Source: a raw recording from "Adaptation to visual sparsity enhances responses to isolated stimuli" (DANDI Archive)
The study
The authors image genetically targeted neurons of the motion-vision pathways in the optic lobe of living, head-fixed flies by two-photon microscopy while the flies view light and dark patterns. They ask whether and how these neurons adapt to stimulus sparsity, that is, whether contrast changes are rare and isolated or dense.

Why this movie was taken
It is one of many recordings in the collection, not chosen for what it shows, and may be uneventful. Mi1 neurons (ON-pathway medulla cells; R19F01 line) of a female, 2-7 days old, express GRAB-ACh3.0, brighter with more extracellular acetylcholine at the cells. One optic-lobe plane; first minute of 15 min. Top: fluorescence. Bottom: change from each pixel's median in this clip (grey none, white brighter, black dimmer). Each frame averages 5 raw frames, about 0.38 s at the stated 13 frames/s (the file also carries a rate of 3). Background was subtracted and both panels smoothed, the bottom more. Speckle is photon noise; paired black and white edges may be tissue motion; faint stripes may be stray stimulus light. Bleaching was not corrected. Stimulus identity and times, spatial scale and orientation are not recorded.

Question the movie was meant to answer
Does the acetylcholine signal at Mi1 neurons change during visual stimulation, and if so when, where and in which direction?

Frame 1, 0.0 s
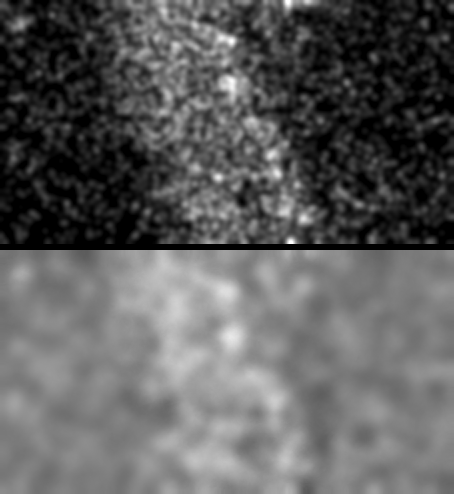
Mi1 neurons repeat once per visual column through the medulla, and their outer membrane here carries GRAB-ACh3.0, a muscarinic-receptor-based sensor that reports acetylcholine reaching the cell surface. From other work, light reduces glutamate release from L1, which relieves inhibition of Mi1 through glutamate-gated chloride channels. Mi1 then depolarizes and releases acetylcholine onto T4, the ON motion detectors. Mi1 also receives cholinergic input, including from L3 and L5, so the sensor cannot separate Mi1's own release from that of its neighbours. The experiment asks whether this transmitter signal follows contrast changes, and whether it adapts when they are dense rather than rare.

The Mi1 arbors form a dim, slanting band of neuropil, with a chain of brighter spots along one edge that are probably column-by-column boutons in one layer, though the layer cannot be identified. At the start, acetylcholine at these arbors appears above its typical level for the minute: much of the band, especially several spots, is brighter than its own median, while the flanking tissue stays near grey. This could be an early visual response, a response to the scanning laser or sensor fluorescence not yet bleached. Later frames should separate a brief transient from slow decline.

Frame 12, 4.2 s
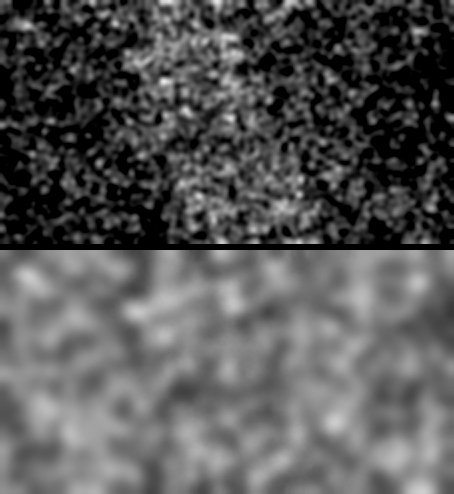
Acetylcholine at the Mi1 arbors is highest at the very start and then declines. The band is about 35% above its typical level at 0.4 s and about 15-20% above it from 1.2 to 3.1 s. Four other flies carrying the same sensor also start high and decline over the first seconds, so this is probably a common effect of recording onset: a response to the scanning laser that settles, sensor bleaching, or both. A patch in the middle of the band brightens at 1.5 s but is gone by 2.3 s, and other spots change place from frame to frame, so no column or bouton shows a sustained release event.

From 3.5 s, speckle grows everywhere, including outside the neuropil where little sensor is expressed, probably because light from the visual display reaches the detector. The arbors stay raised in the first noisy frames, at 3.5-3.8 s, and fall to their typical level only at 4.2 s. In the other flies the signal instead rises at 4.2 s, as expected for ON-pathway Mi1. No such rise is visible here at that moment; these columns may view another part of the display, or the speckle may hide it.

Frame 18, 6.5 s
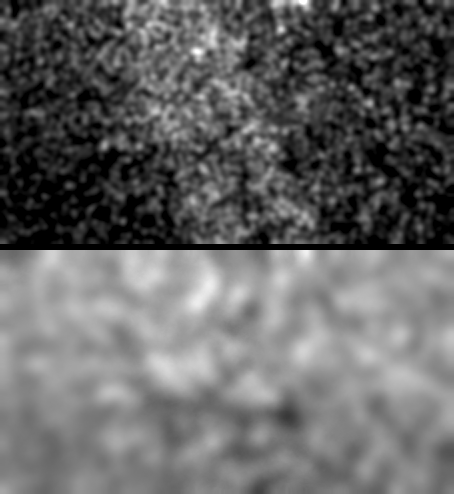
Acetylcholine at the Mi1 arbors recovers at 5.0 s, to nearly 20% above its typical level, when the speckle briefly drops. The band and the boutons along its edge then stand out from near-grey flanking tissue. Speckle returns at 5.4 s, yet the arbors stay more than 10% above typical through 5.8 s and lose the excess only at 6.2 s. This recovery argues against bleaching as the sole cause of the earlier fading. Because the noisy scans at 5.8 and 6.2 s differ in signal but not in speckle, noise or background subtraction explains the fall poorly.

At 4.6 s and again at 5.4 s, a full-width step crosses neuropil and flanking tissue alike, so it is probably stimulus light switching during the scan rather than transmitter release. If so, acetylcholine here is high late in the dark gap, stays high as the light returns, and falls roughly 0.5-1 s into the light, opposite to a simple ON response. At 6.5 s, brightening extends beyond the band, so it is not clear evidence of release. A bright structure appearing at the field's edge from 4.6 s probably reflects slight tissue movement.

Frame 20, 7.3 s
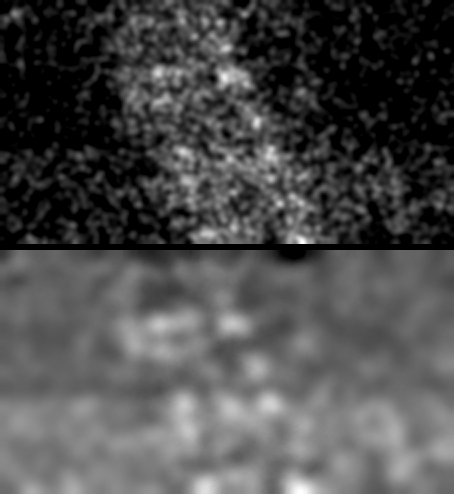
Acetylcholine at the Mi1 arbors rises again across much of the band at 6.9 s, nearly 20% above its typical level, as the speckle eases. Compared with flanking tissue in the same part of the scan, the excess persists at 7.3 s as the speckle returns. This repeats the recovery of 5.0 s. By 7.3 s the excess breaks into separate spots along the bouton edge and deeper in the neuropil, with dim gaps between them. These could be column-sized release sites, but the tissue has shifted: the bright structure at the field's border disappears, leaving a dark patch in the change signal, as another bright spot enters at the opposite border. Boutons moved off their usual places would brighten and darken in the same way.

A full-width step at 7.3 s again separates a quiet part of the scan from a noisier one, probably as stimulus light switches on. Bright spots occur on both sides of it, so the arbors do not dim at the moment the light arrives. Sideways displacement redistributes the signal but would change the band's average by only a few per cent, so it accounts poorly for the broad excess.

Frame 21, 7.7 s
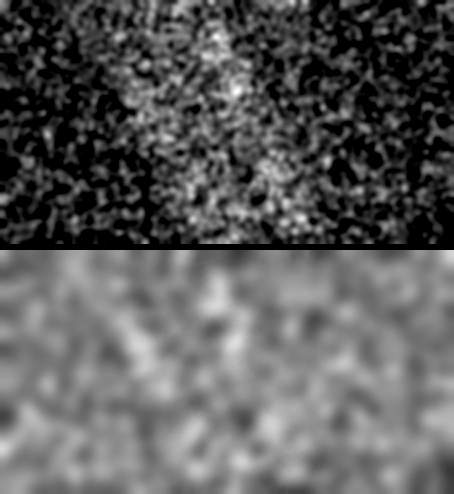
Acetylcholine at the Mi1 arbors remains about 10% above its typical level on average, although patchily, while most of the separate spots seen at 7.3 s have faded or changed place within one averaged frame. The bright spot at the field's border is gone. At the opposite border the dark patch in the change signal has largely filled in, with some brightness back where the earlier structure lay. The tissue has therefore probably slid back toward its usual position, which strengthens displacement over column-sized release as the source of those spots. Two patches along the bouton edge and a streak on the band's other side are the clearest gains, but singly they barely exceed fluctuations in the flanking tissue.

Speckle now fills the whole scan, so the presumed stimulus light was probably on throughout. As at 5.8 s, the raised signal survives the first part of the light. It did not begin with that light, however, because the band was already raised before the speckle returned, so it cannot be read as an ON response.

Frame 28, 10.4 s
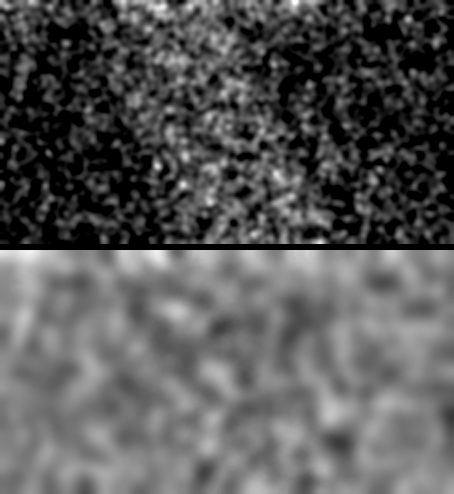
Acetylcholine at the Mi1 arbors follows a cycle of about 2 s that tracks the presumed stimulus light. The band is near or below its typical level in the later light, at 8.1-8.5 s, begins to recover as the speckle drops at 8.8 s, and is about 15% above typical at 9.2 s. It stays that high at 9.6 s, when speckle has returned, with the strongest gain at one end of the band, and falls below typical by 10.0-10.4 s. There is little paired darkening along the band's borders at 9.2 s, so displacement explains the rise less well than it did the spots at 7.3 s. The brightening along one field border at 10.4 s extends past the neuropil.

The sequence now matches those around 5.0 and 6.9 s: recovery in the dark gap, persistence through the first part of the light, then a fall. Early and late parts of a light period carry similar speckle but different signal, so noise or background subtraction is an unlikely cause. Four other flies with the same sensor show signal cycling at these same times, but with peaks in the light, when these arbors are lowest. Here, acetylcholine from inputs excited by light-off, such as L3, or inhibition of these columns by light around their receptive fields could reverse the sign. Neither is tested.

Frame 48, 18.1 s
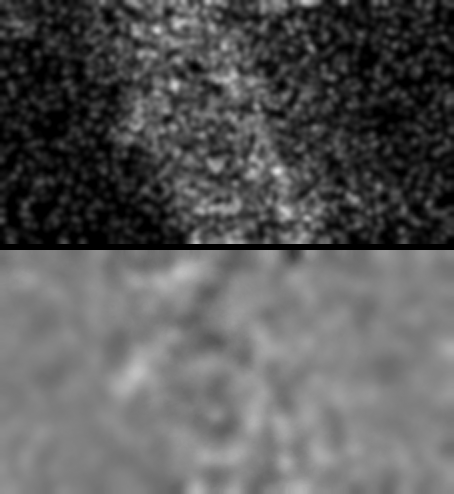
Acetylcholine at the Mi1 arbors keeps cycling with the presumed stimulus light until that light stops at about 16.7 s. Speckle returns near 11.5, 13.5 and 15.4 s, completing seven light periods about 2 s apart since 3.5 s, and is then absent. In each cycle the signal recovers in the dark gap, stays about 10-15% above its typical level early in the light (11.5, 13.8, 15.8 s), and falls roughly 5-10% below it later (12.3, 14.2, 16.2-16.5 s). The strong signal at 11.5 s despite heavy speckle is therefore part of the cycle. The swing, roughly 20% of the band's brightness, shows no clear shrinkage over the seven periods, so no adaptation to the repeated light is evident here.

After 16.7 s the band settles slightly above its median. The cycle fits a stimulus-driven change in transmitter, although its sign is opposite to a simple Mi1 ON response. At 18.1 s, patches along both edges of the band exceed their typical level while parts of its interior are dimmer. This light-dark pairing, absent in this form at 16.9 s, more probably reflects slight tissue movement or a focus shift than local release. Bleaching may contribute to the slow loss of brightness since the start, but cannot produce the repeated recoveries.

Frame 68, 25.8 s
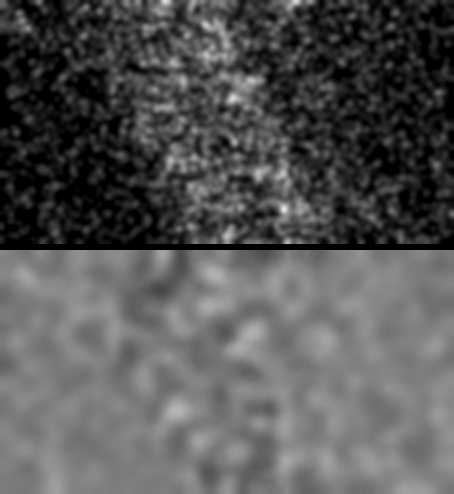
Acetylcholine at the Mi1 arbors shows no sustained, band-wide rise or fall over these 8 s. A modest excess, about 13% at 18.8 s, fades over the next second, and a patch on the bouton edge that stands out at 20.8 s does not hold its excess, so neither is secure evidence of release. By 25.8 s small bright and dim patches intermingle within the band. They vary more than the flanking tissue, but the sensor-bearing arbors also carry more photon noise, so this mosaic need not mean that individual columns are releasing transmitter.

Tissue displacement recurs: from 21.9 to 25.4 s a dark patch marks a structure missing from one field border, strongest around 22-23 s as brightness enters at the opposite border, and it is nearly gone by 25.8 s. This resembles the shift at 7.3 s, yet the band's average stays near typical, so such a slide alone does not mimic a broad acetylcholine rise.

The scans stay quiet throughout, so the display light that drove the 2 s cycle is probably off, or no longer reaches the detector. Without it the cycling stops, which supports the stimulus as its cause.

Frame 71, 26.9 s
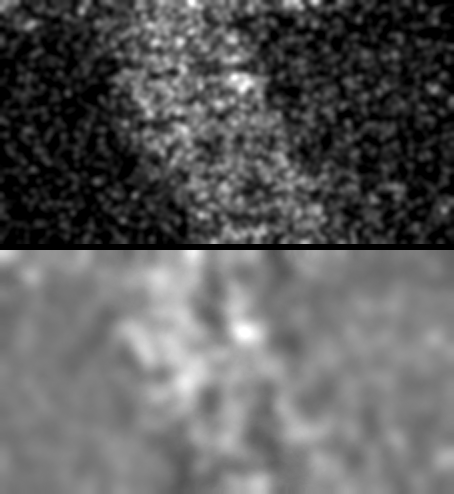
Acetylcholine at part of the Mi1 arbors probably rises abruptly at 26.9 s. From 25.8 to 26.5 s only small, changing patches appear. Then, within one averaged frame, a broad stretch of neuropil toward the end of the band nearer the border structure, mainly on the side away from the bouton chain, becomes clearly brighter than its median, along with one spot on the bouton edge. The flanking tissue stays near grey on average, so a general rise in stray light explains this poorly. Release from Mi1 or its cholinergic inputs could produce this onset. Four other flies with the same sensor brighten at this same time in their recordings, so a shared visual stimulus is the likeliest trigger, even though no stray light accompanies it.

The rise is uneven: dark streaks lie inside the band and beyond the bright bouton, and the far end shows little gain. The bouton edge has probably stepped sideways, but such a step changes the band's average by only a few per cent. A focus change could still bring more sensor-bearing membrane into the plane, particularly if the stimulus also makes the fly move.

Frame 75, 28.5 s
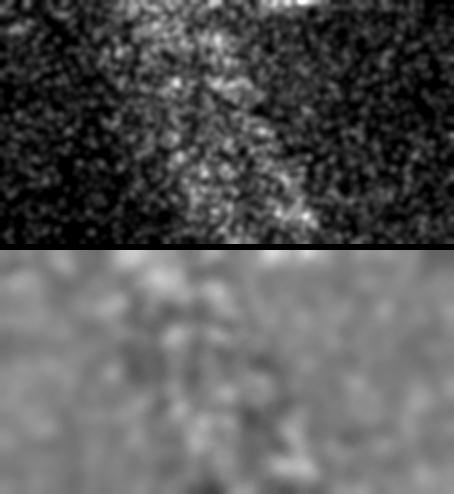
Acetylcholine at the Mi1 arbors rises and falls as a transient lasting a little over a second, and peaks at 27.3 s, about 40% above its level before the onset. The rise that began nearer the border structure now fills the middle and far end of the band, while its starting end has begun to decline and the flanking tissue stays near grey. It weakens by more than half by 27.7 s, and by 28.1-28.5 s the band is close to its median. A brief release from Mi1 or its cholinergic inputs, ended by acetylcholine breakdown and sensor unbinding, would fit this course. Medulla columns are retinotopic, so the spread along the band fits a stimulus crossing the visual field, although the frame interval shows only two steps. The other four flies also peak at about 27.3 s, which supports a stimulus-locked response. The bright bouton of 26.9 s fades to a weak arc by 27.3 s, so it is poorer evidence than the broad rise.

At 28.5 s bright patches alternate with dimmer neuropil, and a structure brightens at the field border beside the band. The tissue has probably shifted again. A coincident focus change is not excluded, but chance movement would not recur at the same time in five flies.

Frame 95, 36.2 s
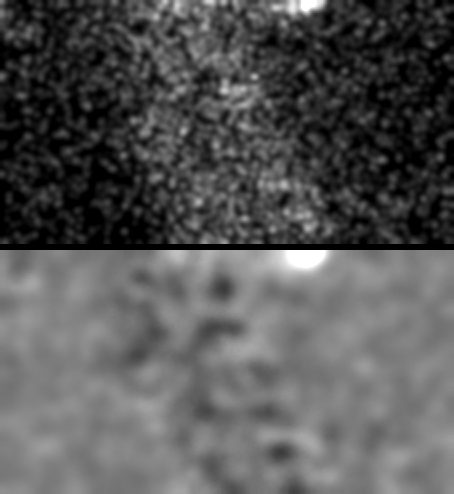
Acetylcholine at the Mi1 arbors shows no new band-wide rise over these 8 s. Instead, from 29.2 s the band settles about 10% below its level before the 26.9-27.3 s transient and stays there. Less acetylcholine after the response, bleaching or a focus change could cause this; three of the four other flies also drop below their earlier level at this time.

Tissue movement explains most of the local change. The structure at the field border beside the band is bright from 29.6 to 31.2 s, fades by 32.3 s, leaves a dark patch at 33.1-33.5 s, is back by 33.8 s and is strongest at 36.2 s. The arbors shift with it. At 33.5 s a dark streak follows part of the bouton edge, and at 35.0-36.2 s several dim patches have brighter neighbours on the side away from that border. This is what would appear if the boutons slid inward as the structure entered, so these pairs should not be read as column-by-column release.

These large shifts never reproduce the broad excess of 26.9-27.3 s, which favours release for that transient, although a different focus shift is not excluded.

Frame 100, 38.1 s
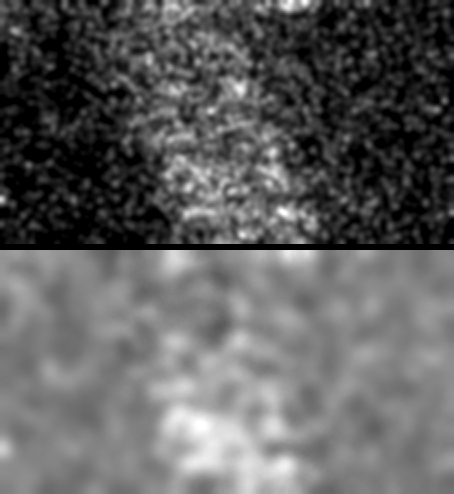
Acetylcholine at part of the Mi1 arbors probably rises abruptly at 38.1 s, more strongly than most earlier changes. Until 37.7 s the band holds only the shifting light-dark pairs of displaced tissue, with the border structure still in view. Within one averaged frame, a broad stretch of neuropil at the end far from that structure then brightens, most on the side away from the bouton chain but also at boutons along it. The gain weakens toward the other end, where patches remain at or below their median. Flanking tissue averages near grey, so stray light explains this poorly.

The abrupt onset resembles 26.9 s, but this rise starts at the opposite end of the band. Release from Mi1 or its cholinergic inputs in one group of columns would fit, probably because a stimulus reached their part of the visual field: two of the other four flies with this sensor also brighten within a second before this moment. The border structure weakens in the same frame, so the tissue probably moved too, and a focus change could add sensor-bearing membrane. Later frames must show whether the excess decays while the tissue stays in place.

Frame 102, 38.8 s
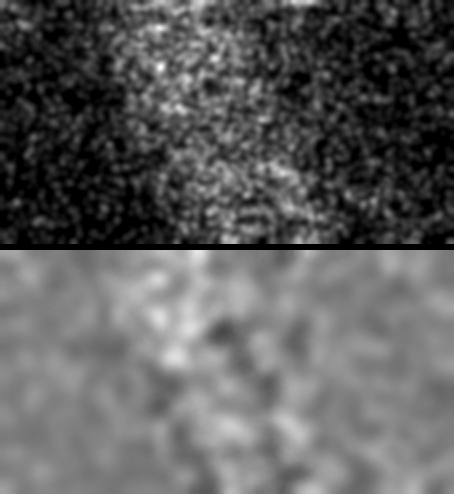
Acetylcholine at the Mi1 arbors rises at successive places along the band within about 0.8 s. The strong excess at the first end has more than halved by 38.5 s, when the broadest gain lies in the middle of the band, on the side away from the bouton chain, and the end with the border structure has begun to rise. By 38.8 s the clearest gain is near that end, weaker and patchy, while flanking tissue stays near grey on average. The transient of 26.9-27.3 s ran the other way, from that end toward the far one. Medulla columns are retinotopic, so stimuli crossing the visual field in opposite directions could recruit release column by column in opposite orders, with acetylcholine breakdown and sensor unbinding ending each local signal. The other four flies are also raised at some point between 37 and 39 s, with peaks at slightly different times, as expected if their columns view different places.

Boutons bright at 38.1 s give way to dark patches at 38.5 s, and light-dark pairs line the band at 38.8 s, so the tissue shifted as well. Sideways movement cannot supply the broad gain, which is about 40% of the preceding level, but a tilting focus change could sweep brightness along the band and is not excluded.

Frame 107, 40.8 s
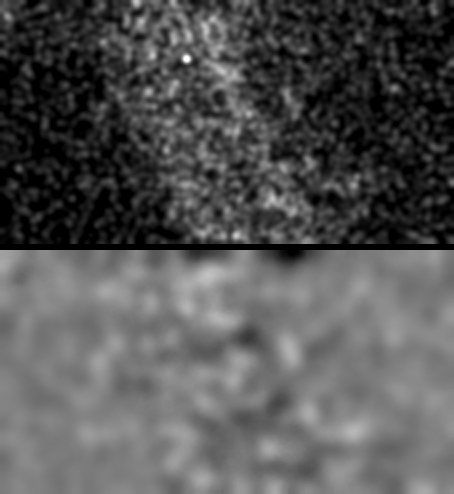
Acetylcholine at the Mi1 arbors is back near its typical level by 39.2 s, so the excess that began at 38.1 s lasted about 1 s, much like the transient of 26.9-27.3 s. Brief release from Mi1 or its cholinergic inputs, ended by breakdown and sensor unbinding, would fit. The light-dark pairs of 38.8 s vanish in the same step, as if the tissue had settled into its usual position, so within this fly alone the return to baseline does not separate release from movement.

From 39.6 s the tissue slides the other way: the border structure starts to leave, and its dark patch is strong from 40.0 to 40.8 s. The bouton-edge patch bright at 40.0 s, alongside brightness at the opposite border, is therefore probably displaced boutons. Weak patches at the structure's end at 40.4-40.8 s are paired with dark spots and keep changing shape. No new release event is evident. This slide is as large as the earlier ones, yet the band's average remains close to typical, so large displacement by itself does not produce a broad rise.

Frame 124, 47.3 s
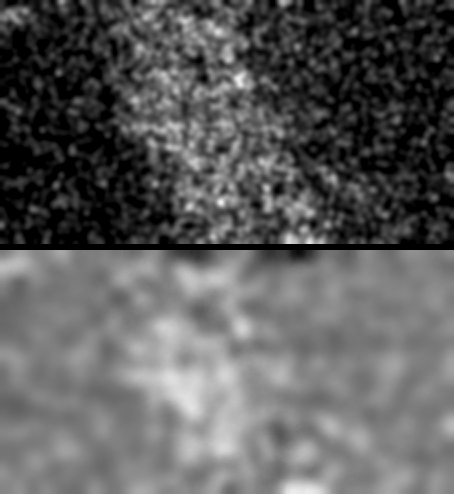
Acetylcholine at the Mi1 arbors rises again between 46.5 and 47.3 s, the third such broad transient after 26.9 and 38.1 s, to about a third above its preceding level. Until 46.2 s the band holds only changing light-dark patches. The end far from the border structure brightens first, strongly at 46.9 s and on both sides of the band including the boutons. By 47.3 s that end has dropped by more than half and the middle is brightest, mostly away from the bouton chain, with a weaker gain toward the structure's end. Flanking tissue averages near grey. This order repeats that of 38.1-38.8 s and fits a stimulus crossing the retinotopic columns in the same direction. The other four flies with this sensor also show a rise within about the two preceding seconds, so the response is probably stimulus-locked.

Movement explains this rise poorly. The border structure's dark patch persists throughout, and a similar displacement at 45.0 s, with brightness at the opposite border, brought no broad gain. The bright spot at that border from 46.5 s is probably displaced tissue, whereas the broad excess favours release from Mi1 or its cholinergic inputs. A focus change could still add sensor-bearing membrane.

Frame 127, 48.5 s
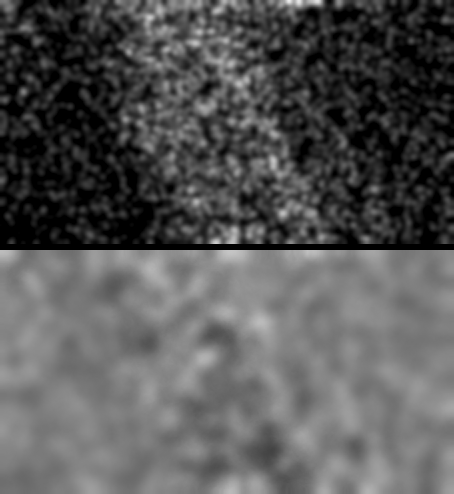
Acetylcholine at the Mi1 arbors returns to about its typical level over roughly 1.2 s. About half of the excess of 47.3 s remains at 47.7 s, spread in patches over much of the band; little is left at 48.1 s, mainly at the end near the border structure that brightened last, and none at 48.5 s. The border structure's dark patch is still present at 47.7 s, though weakening, so the tissue had not fully slid back, which supports a brief release event over sideways displacement. The gradual decline fits acetylcholine breakdown and sensor unbinding. The same sensor in other flies of this collection loses more than half of most flash responses within one averaged frame, so the speed here is not unusual. However, the bright spot at the opposite border disappears by 47.7 s, so some movement did occur.

By 48.1 s the dark patch has largely gone, and at 48.5 s the structure is back. Several patches inside the band, mainly toward the far end, now fall below their median. They could reflect reduced acetylcholine, but with light-dark neighbours and ongoing movement they more probably mark displaced Mi1 processes.

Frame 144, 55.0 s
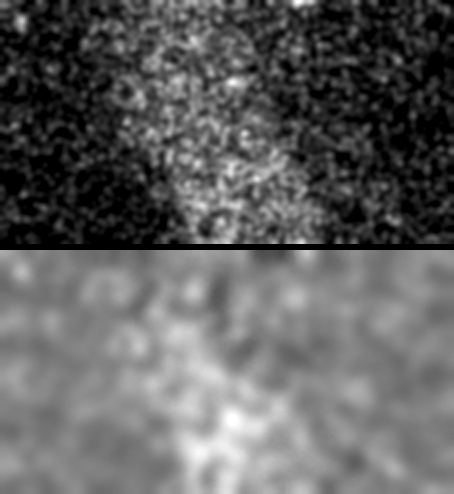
Acetylcholine at the Mi1 arbors rises between 54.2 and 55.0 s, the fourth broad increase and second in size only to that of 27.3 s. From 50.8 to 53.1 s the band lies mostly 5-15% below its median, especially toward the end far from the border structure, and at 53.9 s it is patchy. The rise begins across much of the band at 54.6 s, and by 55.0 s the far end and the middle are much brighter, mostly away from the bouton chain, about 40% above the preceding level, while flanking tissue averages near grey. No clear order along the band can be resolved this time. Recovery to such brightness argues against bleaching as the sole cause of the preceding dimness.

The four peaks come at irregular intervals of about 8-11 s. The other four flies with this sensor also brighten around 54-56 s and near the three earlier rises, so repeated release to a shared stimulus sequence explains them better than spontaneous release. The border structure now pairs a dark patch with a bright one, and dark streaks lie along the bouton edge, so the tissue has shifted sideways too. Brightening far outweighs darkening, so sideways movement alone explains the broad gain poorly; a stimulus-driven focus change remains possible.

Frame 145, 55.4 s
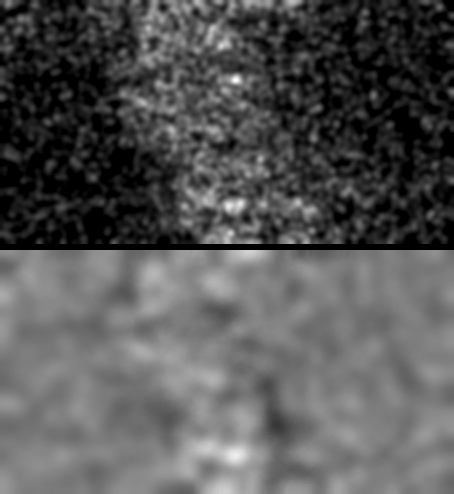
Acetylcholine at the Mi1 arbors no longer shows a broad rise: most of the excess of 55.0 s is lost within one averaged frame. The middle of the band falls to near its median with weak patches, and a clear gain remains only at the end far from the border structure, still away from the bouton chain. That remnant could be acetylcholine still bound to the sensor after a brief release. The collapse elsewhere is faster than after 47.3 s but within what the sensor can follow, since most flash responses in another fly of this collection lose more than half their size in one averaged frame.

The tissue moved in the same step. The border structure's bright part jumps to the other side of its usual place, and a dark streak follows the bouton edge, where boutons have probably slid off their usual places and pulled the band's average down. Dimming also lies beside the band's opposite edge, which a simple sideways slide explains poorly. A focus change accompanying this swing may therefore have sharpened the fall, but it is a weaker explanation for the rise itself, which coincides with rises in other flies.

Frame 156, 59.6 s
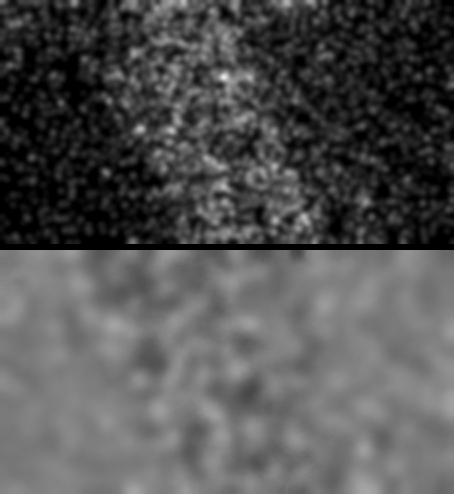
Acetylcholine at the Mi1 arbors shows no new broad rise, and the remnant of the 55.0 s increase is gone. By 56.2 s only a small patch at the end far from the border structure stays clearly bright, and by 56.9 s the band is near its median. At 57.7 s the middle and much of the bouton edge fall below it, while the opposite edge brightens near the structure's end. This fits arbors sliding sideways, perhaps with a focus change. From 57.7 to 59.6 s the band averages about 10% below its median, as it did between earlier transients. Less acetylcholine or slow bleaching could contribute. A bouton-edge spot at 58.9 s does not persist, so it is not secure evidence of release.

Over the minute, Mi1 neuropil shows a 2 s cycle while stimulus light flickers, then four brief, broad increases, on a level that ends more than a quarter below its start. Other flies recorded with this sensor change at the same times, so these are probably responses to a shared visual stimulus by Mi1 or its cholinergic inputs. Recurrent movement and unknown stimulus content still leave their exact cause unproven.

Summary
Mi1 neurons carry ON signals through each medulla column to T4 motion detectors. From other work, light reduces L1's glutamatergic inhibition, so Mi1 depolarizes and releases acetylcholine. GRAB-ACh3.0 on Mi1 reports this release together with acetylcholine from inputs such as L3, which also contacts Mi1 (PMC8967382), and L5.

Here the signal starts about 35% above its typical level and declines over the first seconds. From 3.5 to about 16.7 s, speckle reveals seven periods of stray stimulus light, about 2 s apart. The signal cycles with them: it recovers in each dark gap, stays raised early in the light and then falls, a swing of roughly 20%. After the light stops, the cycling stops too. Four broad transients follow, peaking at 27.3, 38.5, 47.3 and 55.0 s, each about 33-40% above the preceding level and lasting about a second. Between them the band sits slightly below its median, and it ends more than a quarter dimmer than it began; bleaching probably contributes.

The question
Yes, the signal changes, and very probably with the stimulus. Four other flies carrying the same sensor show signal cycling during the same light periods and rises near all four transients, within about 2 s. Timing shared by five flies is hard to explain by chance movement or spontaneous release.

During the light periods the direction here is lower in the later light and higher from the late dark gap into the early light. Early and late light carry similar speckle, so noise alone does not explain it. The other flies instead peak in the light. The four later transients are increases, broadest on the side away from the bouton chain. That of 26.9-27.3 s starts nearer the border structure; those of 38.1 and 46.9 s start at the opposite end and move along the band in 0.4-0.8 s. Sideways movement alone changes the band's average by only a few per cent; a stimulus-driven focus change is not excluded. The 2 s swing does not clearly shrink over seven periods, but without sparse and dense stimuli identified, adaptation to sparsity cannot be judged.

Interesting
1. The broad rises run along the band in opposite orders: one way at 26.9 s, the other at 38.1 and 46.9 s. Because medulla columns are retinotopic, stimuli may be sweeping across the visual field in different directions. Confidence is moderate, with only two or three frames per event. Faster imaging aligned to the stimulus log would test it.

2. These arbors lose signal in the later light, when other flies gain it. Their columns might lie outside the lit area and be inhibited by light around them, or OFF-responsive cholinergic input such as L3 might dominate. Confidence in the reversed sign is moderate; in its cause, low. Mapping receptive fields, and silencing L3 and Mi1 separately, would separate these.

3. Tissue shifts accompany several rises, yet larger shifts at 29-37 and 40-46 s bring none. The stimulus may make the fly move as well as driving acetylcholine release. Confidence that release contributes is moderate. A co-expressed red reference, an acetylcholine-insensitive GRAB mutant and video of the fly would distinguish movement from transmitter.

